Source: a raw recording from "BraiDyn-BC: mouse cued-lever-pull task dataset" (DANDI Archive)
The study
The collection links activity across the mouse dorsal cortex to movement and to behavioural change while water-restricted, head-fixed mice learn over 15 sessions to pull a lever after a tone for water. Mice were also imaged at rest.

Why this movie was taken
It is one of many recordings, a resting session after the task on training day 15, with the mouse satiated. No tones or rewards; the lever is free to pull. Awake female, VGluT1-Cre::Ai162, 152 days old. GCaMP6s in excitatory neurons reports population calcium, not single cells, through the intact skull. Olfactory bulbs top, visual cortex bottom, left hemisphere left. Left panel: blue-excited fluorescence, fixed contrast. Right panel: blue dF/F minus violet (calcium-insensitive) dF/F, against each pixel's 25th percentile in this clip, -4.5% (black) to +35.5% (white); some blood-flow signal remains on vessels. Excerpt 0-59.4 s, 199 frames, about 0.3 s apart, each averaging 9 raw frames, so faster events are blurred. Motion-corrected by the authors; no bleaching correction. Scale not recorded. Logged: lick contact 22.5 s; lever pull 33.8 s; body movement (2 s means, 1 = session average) 3.0 at 16-18 s, 2.1 at 22-24 s, 2.9, 2.4 and 7.6 over 30-36 s, otherwise 0.3-1.2.

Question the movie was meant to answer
How does activity across the dorsal cortex vary at rest, and does it relate to spontaneous movement?

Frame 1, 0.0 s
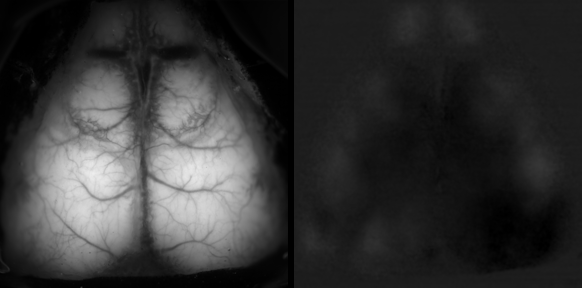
Excitatory neurons across both hemispheres of the dorsal cortex are being read out as pooled calcium. When they fire, calcium enters through voltage-gated channels, binds GCaMP6s and raises its fluorescence. Each patch sums many cell bodies, dendrites and axons, and the sensor's slow decay stretches brief bursts over about a second. The raw fluorescence shows the olfactory bulbs in front, then frontal motor, somatosensory and, at the back, visual cortex, divided by the midline sinus and crossed by surface vessels whose haemoglobin absorbs light. In other mouse work, callosal and thalamic connections tie matching areas of the two sides together, while arousal and movement drive widespread activation. With no cues or rewards and the mouse satiated, this session asks which patterns the network makes by itself, and whether they follow spontaneous movement.

The cortex starts in a low-activity state, consistent with the little body movement logged now. Most of it sits near or slightly below its baseline, lowest in the medial cortex and right posterior visual territory. Only the olfactory bulbs and lateral cortex, most clearly on the right, probably near barrel cortex, are slightly raised. Both hemispheres are therefore quiet but not uniform; one frame cannot tell whether that lateral patch is rising or fading.

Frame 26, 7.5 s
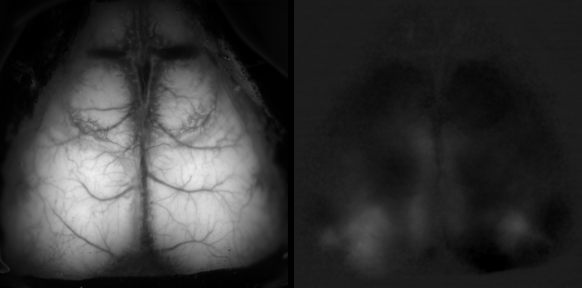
While the mouse stays fairly still, its cortex moves through a series of brief regional activations. The lateral patches seen at the start were fading; at 0.6 s anterolateral frontal cortex is active in mirrored patches while visual cortex falls below baseline, and by 1.2 s almost the whole cortex is low. At 1.8-2.1 s excitatory populations in lateral somatosensory (probably barrel) and medial frontal cortex of both hemispheres become active together (about 10%), before visual cortex does. Visual cortex and the bulbs join by 2.4 s, and left visual cortex with a midline band (probably retrosplenial and medial motor) leads at 3.0-3.3 s. Right visual cortex takes over at 5.4-5.7 s, reaching about 20%, then frontal cortex as left visual cortex dips at 6.3 s. Now visual territory is active again, broadly on the left but only in a lateral patch on the right, while frontal cortex is low.

The mirrored patches fit callosal or shared thalamic drive, but visual cortex repeatedly breaks that symmetry, so local or one-sided inputs probably contribute. Logged body movement is below average, so large movements are not needed for these patterns; whisking or small arousal shifts remain possible.

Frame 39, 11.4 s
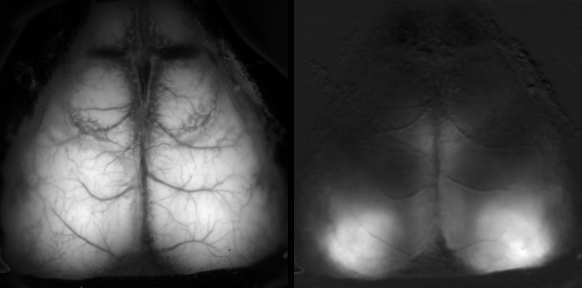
Excitatory populations in visual cortex of both hemispheres have just fired in a strong, near-simultaneous burst, the largest so far. From a near-quiet state at 10.8 s, visual calcium climbs towards the top of the scale within 0.6 s, while frontal cortex and most somatosensory cortex stay low. A weaker band beside the midline, probably retrosplenial and medial motor/cingulate cortex, rises with it; in other mouse work these areas are strongly interconnected with visual cortex.

Before this, the cortex alternated between broad and quiet states: a widespread rise at 8.1 s, a lull at 8.7 s, then frontal and lateral somatosensory activation at 9.6 s, strongest laterally on the right.

The symmetry and speed favour a shared drive, perhaps a change in visual input, an eye movement or a thalamocortical burst; none was recorded here. Vessel and skull edges appear now, suggesting a slight brain shift, so a small twitch or blink is possible, although logged body movement is not high.

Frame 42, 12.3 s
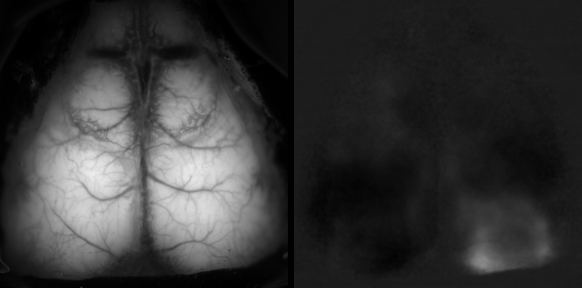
The visual burst is ending, slightly sooner in the left hemisphere than in the right. Left visual calcium halves within 0.3 s and drops below baseline at about 12.2 s, whereas right visual cortex still holds about three quarters of its peak at 11.7 s and reaches baseline about 0.3-0.4 s after the left. Right visual cortex fades from its centre, leaving a rim brightest at its posteromedial edge. Since both sides carry the same sensor, slow GCaMP6s decay alone is unlikely to explain this lag; firing probably continued briefly longer on the right, perhaps in posterior V1 and neighbouring higher visual areas. A shared trigger could therefore have started the burst, with local recurrent or one-sided input prolonging it.

The midline band fades too, while posterior somatosensory cortex sinks below baseline, especially on the left. That may reflect reduced firing, inhibition or residual blood-flow signal. The vessel edges vanish as well, so the brain shift was brief, which keeps a small twitch or blink plausible.

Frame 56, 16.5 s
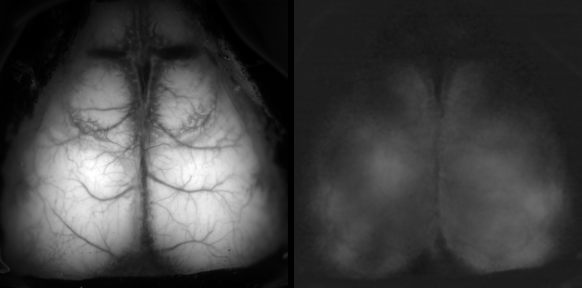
Excitatory populations in the visual cortex fall silent together after their burst, then activity returns first in medial body-map cortex, next laterally and in front, and finally across most of the posterior cortex. By 12.9 s both visual areas are well below baseline, the left more broadly, while two mirrored medial somatosensory foci (probably hindlimb or trunk) are already active; this activation spreads forward and then shifts laterally by about 14 s. A low centre, probably V1, persists on each side to 14.7 s, while the right posteromedial rim recovers earlier, and it returns on both sides at about 16.2 s. Post-burst inhibition or adaptation could do this; delayed blood-flow signal may add to it.

The olfactory bulbs rise from about 14.1 s, and by 14.7-15.0 s lateral somatosensory (probably barrel) and frontal motor cortex join them on both sides, strongest laterally on the right. That combination would fit sniffing and whisking, neither recorded here. It largely fades by 15.9 s.

At 16.5 s calcium is raised across somatosensory, visual and medial cortex, with a focus in left medial somatosensory cortex, possibly hindlimb or trunk, while the bulbs are quiet. This falls within the 16-18 s bin of raised body movement, so movement or arousal drive is likely, but 2 s averages cannot show which came first.

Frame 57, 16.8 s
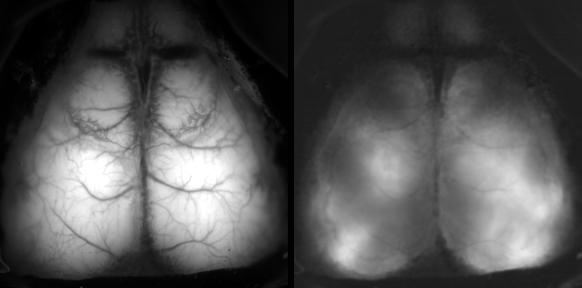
Excitatory populations across the posterior cortex now surge together, turning the weak activation at 16.5 s into one of the strongest and most widespread events so far. Within about 0.3 s calcium climbs steeply in left medial somatosensory cortex, in a right-sided band running from medial somatosensory (probably hindlimb and trunk) to posterolateral cortex, and in lateral visual cortex on both sides. The raw fluorescence brightens too, and the rise is faster than typical blood-flow responses, so synchronous firing is the likely cause.

The surge grows mostly from areas already raised, as if the same drive strengthened. Left lateral somatosensory cortex and the medial posterior cortex (probably retrosplenial) rise much less, to about 10% against more than 20% in the medial body map; frontal cortex rises modestly, and the bulbs become active again. Unlike the visually centred burst at 11.4 s, this one strongly engages body-map cortex during the logged movement. Limb or trunk feedback plus arousal is therefore plausible, but the order of movement and firing remains unresolved.

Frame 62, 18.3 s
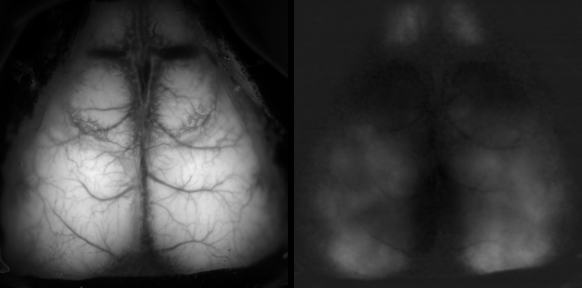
Excitatory populations finish the surge in sequence: body-map cortex peaks first, visual cortex slightly later, and then firing collapses almost everywhere. Medial somatosensory calcium is highest at about 17.1 s and already falling at 17.4 s, when visual calcium reaches the top of the scale on both sides, more extensively on the right. The sequence could mean spreading cortical activity or separate bodily and visual or arousal inputs.

The bulbs peak later still, at about 17.7 s, and remain moderately raised at 18.3 s, perhaps with sniffing. By then only moderate posterior and lateral cortical activity remains, while frontal and medial posterior cortex (probably retrosplenial) are below baseline; medial posterior cortex never joined strongly and sank early.

The drop roughly coincides with the end of the 16-18 s movement bin, so loss of movement-related drive is plausible. Inhibition could sharpen it, but delayed blood-volume increase, incompletely corrected, may also deepen the medial dip.

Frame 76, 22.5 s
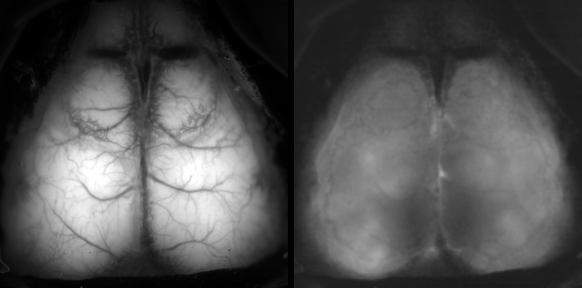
Excitatory populations across almost the whole dorsal cortex activate together, starting just before the logged lick. From a near-quiet state at 21.9 s, frontal, lateral somatosensory and left visual cortex already rise to about 8-12% at 22.2 s, in the 0.3 s interval before the contact; by 22.5 s medial somatosensory cortex and right visual cortex have joined strongly, and raw fluorescence brightens in medial somatosensory cortex. Feedback from the completed lick therefore cannot have started the rise; preparation, earlier jaw, tongue or body movement, or arousal could, with feedback adding later. Medial posterior cortex, probably retrosplenial, rises least, again setting it apart from body-map areas. The midline sinus and brain edges also light up, so brain shift or uncorrected blood signal may add to the rise at this moment.

Before this, activity was local. After a bilateral visual rise at 18.9-19.2 s, left visual cortex stayed active almost alone at 19.8 s, then frontal and lateral somatosensory (probably barrel) cortex joined bilaterally at 20.4-21.0 s before fading. One-sided drive and whisking are possible explanations. The bulbs stayed weakly raised until about 18.9 s.

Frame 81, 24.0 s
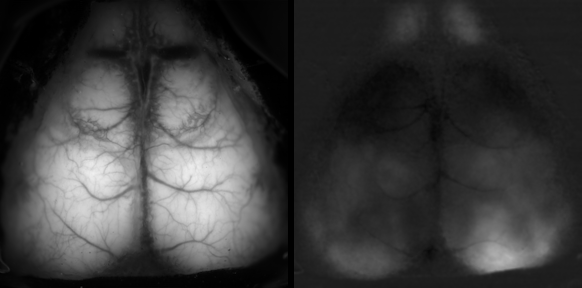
Excitatory populations carry the lick-associated activation to a posterior peak, then shut down from front to back. Frontal cortex is already fading by 23.1 s, while medial somatosensory cortex, including a small left focus, peaks at about 22.8-23.1 s and visual cortex at about 23.1 s on both sides. By 24.0 s frontal cortex is below baseline, through reduced firing, inhibition or delayed blood volume, and mainly right visual cortex stays strongly active. The sinus brightening is gone by 22.8 s while cortical signal keeps rising, so brain shift cannot explain most of this event.

Late visual activity and weak retrosplenial engagement echo the 16.8 s surge, and right visual cortex outlasts left as after the 11.4 s burst. A brief movement-related drive followed by longer arousal or visual input, prolonged locally on the right, is plausible. The bulbs switch on only after the cortical rise, clearly by 23.1 s, and persist; sniffing after the lick could explain this, but breathing was not recorded here.

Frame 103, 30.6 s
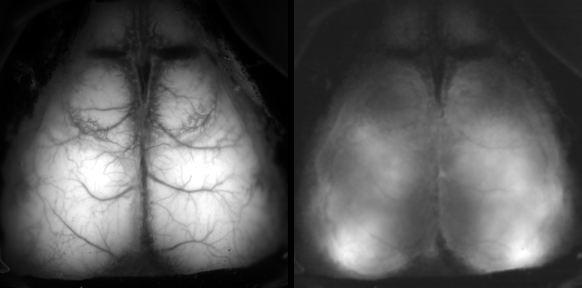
Excitatory populations across most of the dorsal cortex are active together again as logged movement rises (2.9 in the 30-32 s bin), but this time visual cortex leads. After a brief low at 29.7 s, compact lateral visual patches switch on together in both hemispheres at 30.0 s (about 12%) while body-map cortex is still near baseline. By 30.3 s visual calcium is near 25% and medial somatosensory cortex about 10%; by 30.6 s medial somatosensory cortex and a broad right band reaching posterolateral cortex have climbed steeply too. Raw fluorescence brightens over body-map cortex. Frontal cortex rises less, and medial posterior cortex, probably retrosplenial, again joins weakly. The final spread resembles 16.8 s, supporting a shared movement or arousal drive, but the different order suggests a visual or eye-related trigger, or a drive that reaches visual cortex first. Edges along the midline suggest slight brain shift, which probably adds little.

Before this, without large logged movement, the cortex cycled through smaller states: near-quiet at 25.2 s with left visual cortex below baseline, bulbs with weak lateral activity at 26.1 s, barrel and medial frontal foci at 26.7-27.0 s, then bilateral visual activation at 27.3-28.5 s. At 29.1-29.4 s lateral somatosensory (probably barrel) and medial frontal patches were active bilaterally, perhaps with whisking, while right visual cortex outlasted left.

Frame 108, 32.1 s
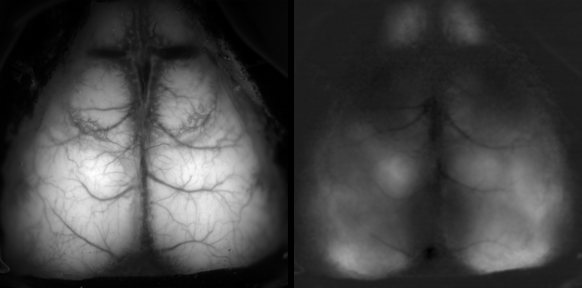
Excitatory populations carry the surge to its peak at about 31.2 s, then lose activity from front to back while the olfactory bulbs stay active. A left medial somatosensory focus, probably hindlimb or trunk, and the broad right somatosensory-to-posterolateral band strengthen with visual cortex on both sides. Visual cortex stays near its peak at 31.5 s as body-map cortex begins to dim. By 32.1 s frontal cortex is below baseline, leaving moderate activity in the left focus, right somatosensory cortex and visual cortex bilaterally, only slightly broader on the right. Retrosplenial territory again never joins strongly and sinks early.

The bulbs rise from about 30.6 s and outlast the frontal decline, as after the lick; sniffing is plausible. Logged movement averages 2.9 over 30-32 s and 2.4 over 32-34 s, but such averages cannot say whether the mouse was still moving as calcium fell. Loss of movement drive, adaptation or inhibition therefore all remain possible, while the darkening sinus and frontal veins suggest that rising blood volume deepens the medial and frontal dips.

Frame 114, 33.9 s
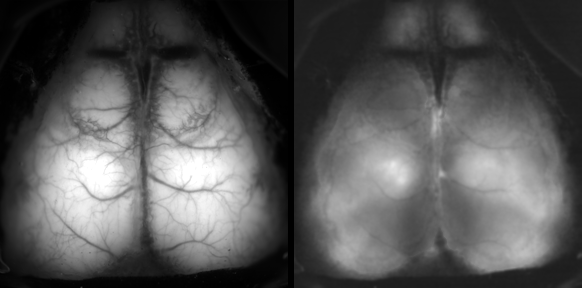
Excitatory populations across the dorsal cortex grow quiet, then fire together again around the lever pull logged at 33.8 s. By 33.0 s the bulbs and most of the cortex are near baseline, and visual cortex has dipped below it in patches on both sides; medial body-map cortex alone keeps about 5% of signal. The visual undershoot is a milder version of 12.9 s and fits adaptation or inhibition, perhaps with residual blood signal.

From 33.3 s calcium climbs again in the left medial somatosensory focus, the right somatosensory band and the bulbs, then steeply through 33.9 s as lateral visual cortex joins. Body-map cortex thus leads visual cortex, the reverse of 30.0-30.6 s. Frontal and medial posterior cortex (probably retrosplenial) rise less. The rise is present 0.2-0.5 s before the pull, so feedback from the completed pull cannot have started it; preparation, earlier limb or postural movement, or arousal could. Its spread well beyond forelimb cortex favours a whole-body or arousal drive. Bulbs and cortex now rise together, unlike after the lick. Bright sinus edges suggest brain shift, but the raw brightening over body-map cortex supports real firing.

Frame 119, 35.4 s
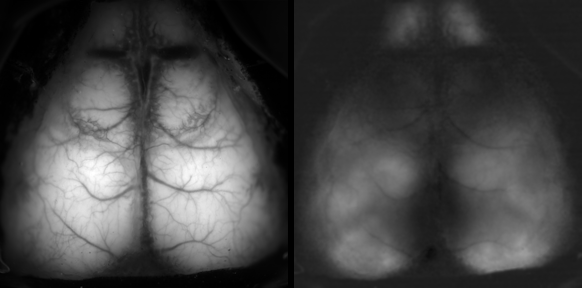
Excitatory populations reach the pull-associated peak in body-map and visual cortex together, then lose activity across the whole dorsal cortex. The left medial somatosensory focus, probably hindlimb or trunk, hits the top of the scale at 34.2 s, about 0.4 s after the logged pull, as visual cortex also peaks on both sides. Visual cortex then holds its level until about 35.1 s while body-map calcium declines, by nearly a third in the left focus. Frontal cortex fades from about 34.5 s, nearing baseline with retrosplenial territory by 35.4 s, while posterior visual cortex and the bulbs stay moderately active. The left focus exceeds its right counterpart (about 34% against 28%), more than after the lick (21% against 18%), whereas the surges at 17.1 and 31.2 s were almost balanced. Feedback from the right forelimb, which this mouse uses for the lever in the task, or an asymmetric posture could add this to a shared arousal drive, though one pull cannot settle it.

This 34-36 s bin holds the strongest logged movement (7.6), yet calcium falls within it. Either the movement came mostly early, or adaptation and inhibition end firing despite it; 2 s averages cannot say. The sinus darkens during the fall, so rising blood volume probably deepens the midline dip.

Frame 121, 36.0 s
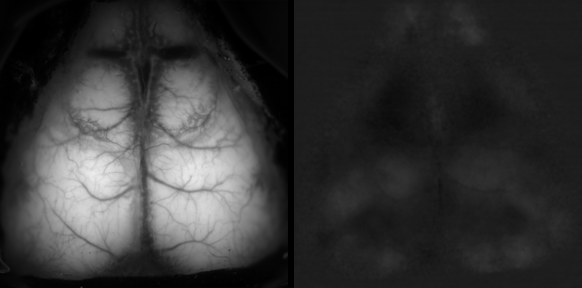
Excitatory populations across the dorsal cortex nearly complete their shutdown after the lever pull, returning the network to a quiet state within 0.6 s. Calcium drops quickly in visual and somatosensory cortex on both sides, leaving only faint activity in the left medial somatosensory focus, the right somatosensory band and posterior visual cortex. A fall this steep with a slow sensor suggests that synchronous firing stopped almost everywhere at about the same time, rather than tapering off. Logged movement returns to average or below from 36 s, so loss of movement or arousal drive may contribute, alongside adaptation or inhibition.

The bulbs fade with the cortex this time, instead of outlasting it as after the lick; a brief sniffing bout ending is possible.

Frontal motor cortex sinks below baseline in mirrored patches, while retrosplenial territory and the dark sinus recover toward baseline. One brain-wide blood-volume change therefore cannot explain both; reduced frontal firing or a regionally delayed blood signal is more likely.

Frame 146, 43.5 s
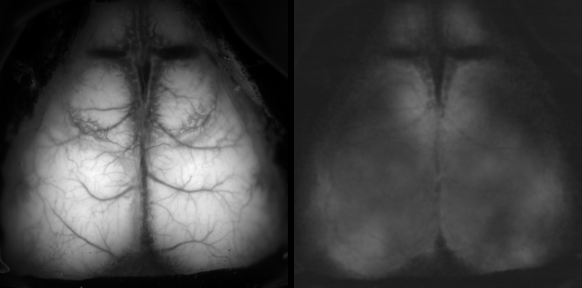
With logged movement back to about average or below, excitatory populations return to weaker, shifting regional patterns instead of cortex-wide surges. Frontal cortex recovers by 37.2 s as lateral somatosensory cortex dips on both sides. At 38.4 s left visual cortex is active while right posterior visual cortex is below baseline; by 40.2-40.5 s the imbalance reverses, with right visual cortex strongly active (12-14%) and left weak, before both join at 40.8 s. One-sided or local drive thus overrides callosal coupling in either direction. Somatosensory cortex activates bilaterally at 39.6 s, with medial foci on both sides. Body-map activation therefore does not need large movement, though small postural shifts remain possible. By 41.1 s mainly posterior visual and lateral patches remain.

At 42.3 s retrosplenial cortex rises in mirrored bands with frontal and visual cortex, while central somatosensory cortex stays low. This nearly reverses the movement-linked pattern and shows that retrosplenial populations are not simply unresponsive. In other mouse work, retrosplenial cortex receives strong input from anterior cingulate as well as motor and visual cortex (PMC13181125), so a midline network is a plausible reading here. By 43.5 s activity has spread moderately across the cortex, strongest in medial frontal cortex, and the bulbs have switched from below baseline to active, perhaps with sniffing or rising arousal.

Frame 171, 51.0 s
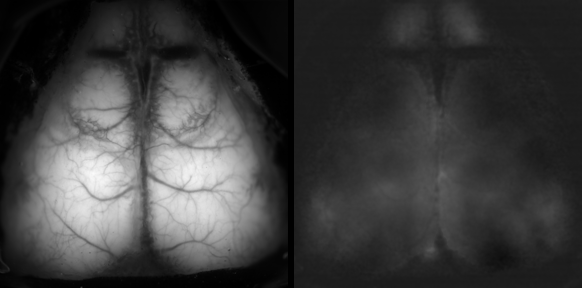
While logged movement stays near or below average, excitatory populations pass activity between mirrored regional groups about every second, with no cortex-wide surge. The frontal-midline activation fades by 44.7 s, leaving the bulbs and lateral somatosensory (probably barrel) cortex active together, a pairing that again fits sniffing and whisking. At 45.9 s anterolateral frontal motor and visual cortex are active on both sides, while the somatosensory territory between them falls below baseline. Competing network drive or inhibition could produce this opposition, with residual blood signal possibly adding to it.

Somatosensory cortex recovers by 48.6 s, more strongly on the right. At 49.8 s retrosplenial bands light up with visual patches, larger on the left, while lateral frontal cortex is low. Retrosplenial populations can therefore join visual cortex without strong frontal activity, unlike at 42.3 s, so their partners appear to change. By 50.7 s visual cortex on both sides is well below baseline and little cortical activity remains; by 51.0 s midline and posterolateral populations have rebounded to 5-7%, leaving only a low patch in right visual cortex. The bulbs have been active again since about 50.1 s, through both states. Their repeated switching suggests intermittent olfactory or respiratory drive.

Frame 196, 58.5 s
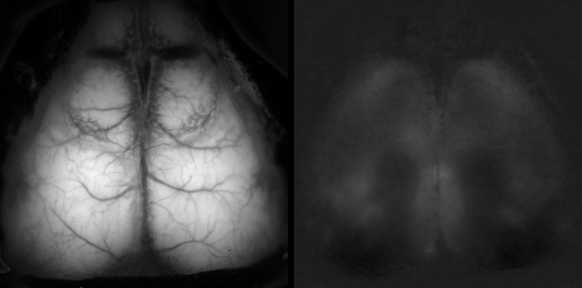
With no large movement logged, excitatory populations swing between near-silence and small mirrored networks. The bulbs peak at 51.9 s; at 52.2-52.5 s, while they are still moderately raised but fading, almost the whole cortex falls well below baseline, the deepest lull of the clip. Bulb activity can therefore occur without cortical activation. Synchronous pauses in firing are likely, with residual blood signal possibly deepening them. Anterolateral frontal cortex returns first, at 52.8 s, in mirrored patches while left visual cortex is still silent.

By 53.4 s retrosplenial bands and posterior visual patches recover as the bulbs fall quiet. At 53.7-54.0 s lateral somatosensory (probably barrel) and medial frontal cortex activate together on both sides (11-13%), the strongest event of this interval, leaving small remnants at 54.6 s with focal left visual activity. In other mouse work, barrel cortex projects densely to whisker motor cortex (PMC5938399), which fits whisking, though it was not recorded. The bulbs rise only as this fades, so any sniffing did not start it.

After medial frontal activity at 56.1 s and a broad lull at 57.3 s, retrosplenial and anterolateral frontal cortex rise together by 58.5 s, with a left posterolateral patch, while visual cortex is below baseline. Retrosplenial activation therefore does not require visual cortex. Movement accompanies the largest body-map surges here, but rest clearly generates its own changing patterns.

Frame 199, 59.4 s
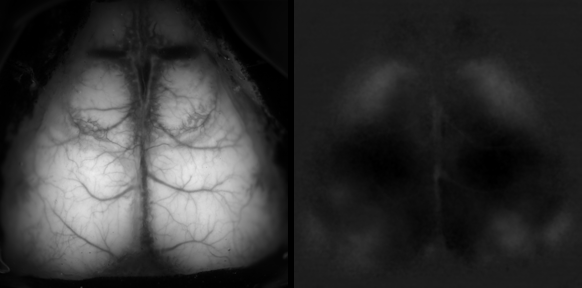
Excitatory populations switch within a second from the retrosplenial-frontal pattern to a nearly opposite one, with somatosensory cortex silenced between active frontal and visual territories. Retrosplenial calcium weakens by 58.8 s, as medial frontal and posterolateral patches show briefly on both sides, and is gone by 59.1 s. Somatosensory cortex then sinks far below baseline in mirrored zones, while right visual cortex activates before left. By 59.4 s anterolateral frontal motor cortex, having dipped, is active again on both sides.

This repeats the 45.9 s arrangement, suggesting a recurring network state. The sinus and its tributaries stay nearer baseline while the tissue around them darkens, so reduced synchronous firing, perhaps with inhibition, probably explains more of the fall than vessel signal. In other mouse work anterolateral motor cortex helps plan licking, but no lick is logged.

With movement logged near or below average, the resting cortex still reorganises quickly; large movements seem to add broad body-map and visual surges to these ongoing patterns, though one minute cannot establish cause.

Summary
Excitatory neurons of the dorsal cortex fire in regional groups, and GCaMP6s reports each group's pooled calcium. Callosal and thalamic connections known from other work probably explain why most patterns are mirrored. From a quiet start (0.0 s), frontal, lateral, visual and midline groups took turns about every second. Visual cortex of both hemispheres burst strongly at 11.4 s, then fell below baseline.

Four broad surges followed, at 16.5-17.4 s, 22.2-23.1 s (starting just before the lick), 30.0-31.5 s and 33.3-35.1 s (around the lever pull). Each averaged 16-18% across the cortex at its peak, against 8% or less at any other time. Each engaged medial somatosensory and visual cortex, with frontal cortex fading early and retrosplenial cortex joining weakly. The starting area differed: frontal and lateral at 22.2 s, visual at 30.0 s, body-map at 33.3 s; visual activity tended to persist longest. Shutdown was fast, nearly complete by 36.0 s; adaptation, inhibition or loss of drive could cause it, with blood volume deepening some dips.

Afterwards, smaller networks returned, including retrosplenial-frontal activity (42.3, 58.5 s), barrel-medial frontal activity (53.7 s) and frontal-visual activity with silenced somatosensory cortex (45.9, 59.4 s).

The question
The movie answers this partly. It clearly shows that resting activity varies continuously: local, mostly mirrored patterns appear without large logged movement (7.5, 38.4-59.4 s), and even the strong visual burst at 11.4 s does. Activity also relates to movement: all four broad surges fall within the raised-movement bins (16-18, 22-24, 30-36 s), and across 2 s bins cortex-wide signal follows logged movement (r = 0.80).

The relation is not simple. The strongest movement bin (7.6) has no proportionately larger surge, and in this mouse's pre-training resting recording similarly large cortex-wide averages, more visual and frontal or lateral in pattern, also arose in bins of below-average movement. Two-second averages, four events and possible brain shift or blood signal leave order and cause unresolved. The rises at 22.2 and 33.3 s precede the lick and the pull, so feedback from those completed acts did not start them, but earlier movement may have.

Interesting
1. Somatosensory cortex falls far below baseline while anterolateral frontal and visual cortex are active (45.9, 59.4 s; map correlation 0.72). This could be a recurring state with active suppression. Confidence: moderate for the pattern, low for the mechanism. Test: look for recurrence across sessions, and record inhibitory neurons or spikes with haemodynamics measured separately.

2. Visual cortex often loses its symmetry. Right outlasts left after strong events (11.7-12.3, 24.0, 29.1-29.4 s), but in quieter periods left dominates at least as often (3.0, 19.8, 38.4 s), and right takes over at 5.7 and 40.5 s. One-sided visual input or local recurrence could prolong firing. Confidence: high that asymmetry switches, low for a lasting bias. Test: compare mice in darkness with eye tracking, and silence the opposite visual cortex.

3. Barrel and medial frontal cortex rise and fall together outside the surges (r = 0.84), whereas the olfactory bulbs follow them only loosely: sometimes together (15.0, 44.7 s), sometimes later (54.6 s), sometimes while cortex is low (52.2 s). Whisking may drive the cortical pair and sniffing the bulbs, with intermittent coupling. Confidence: high for the cortical pair, low for the bulb link and the cause. Test: record breathing and whiskers at full frame rate, then block nasal airflow.

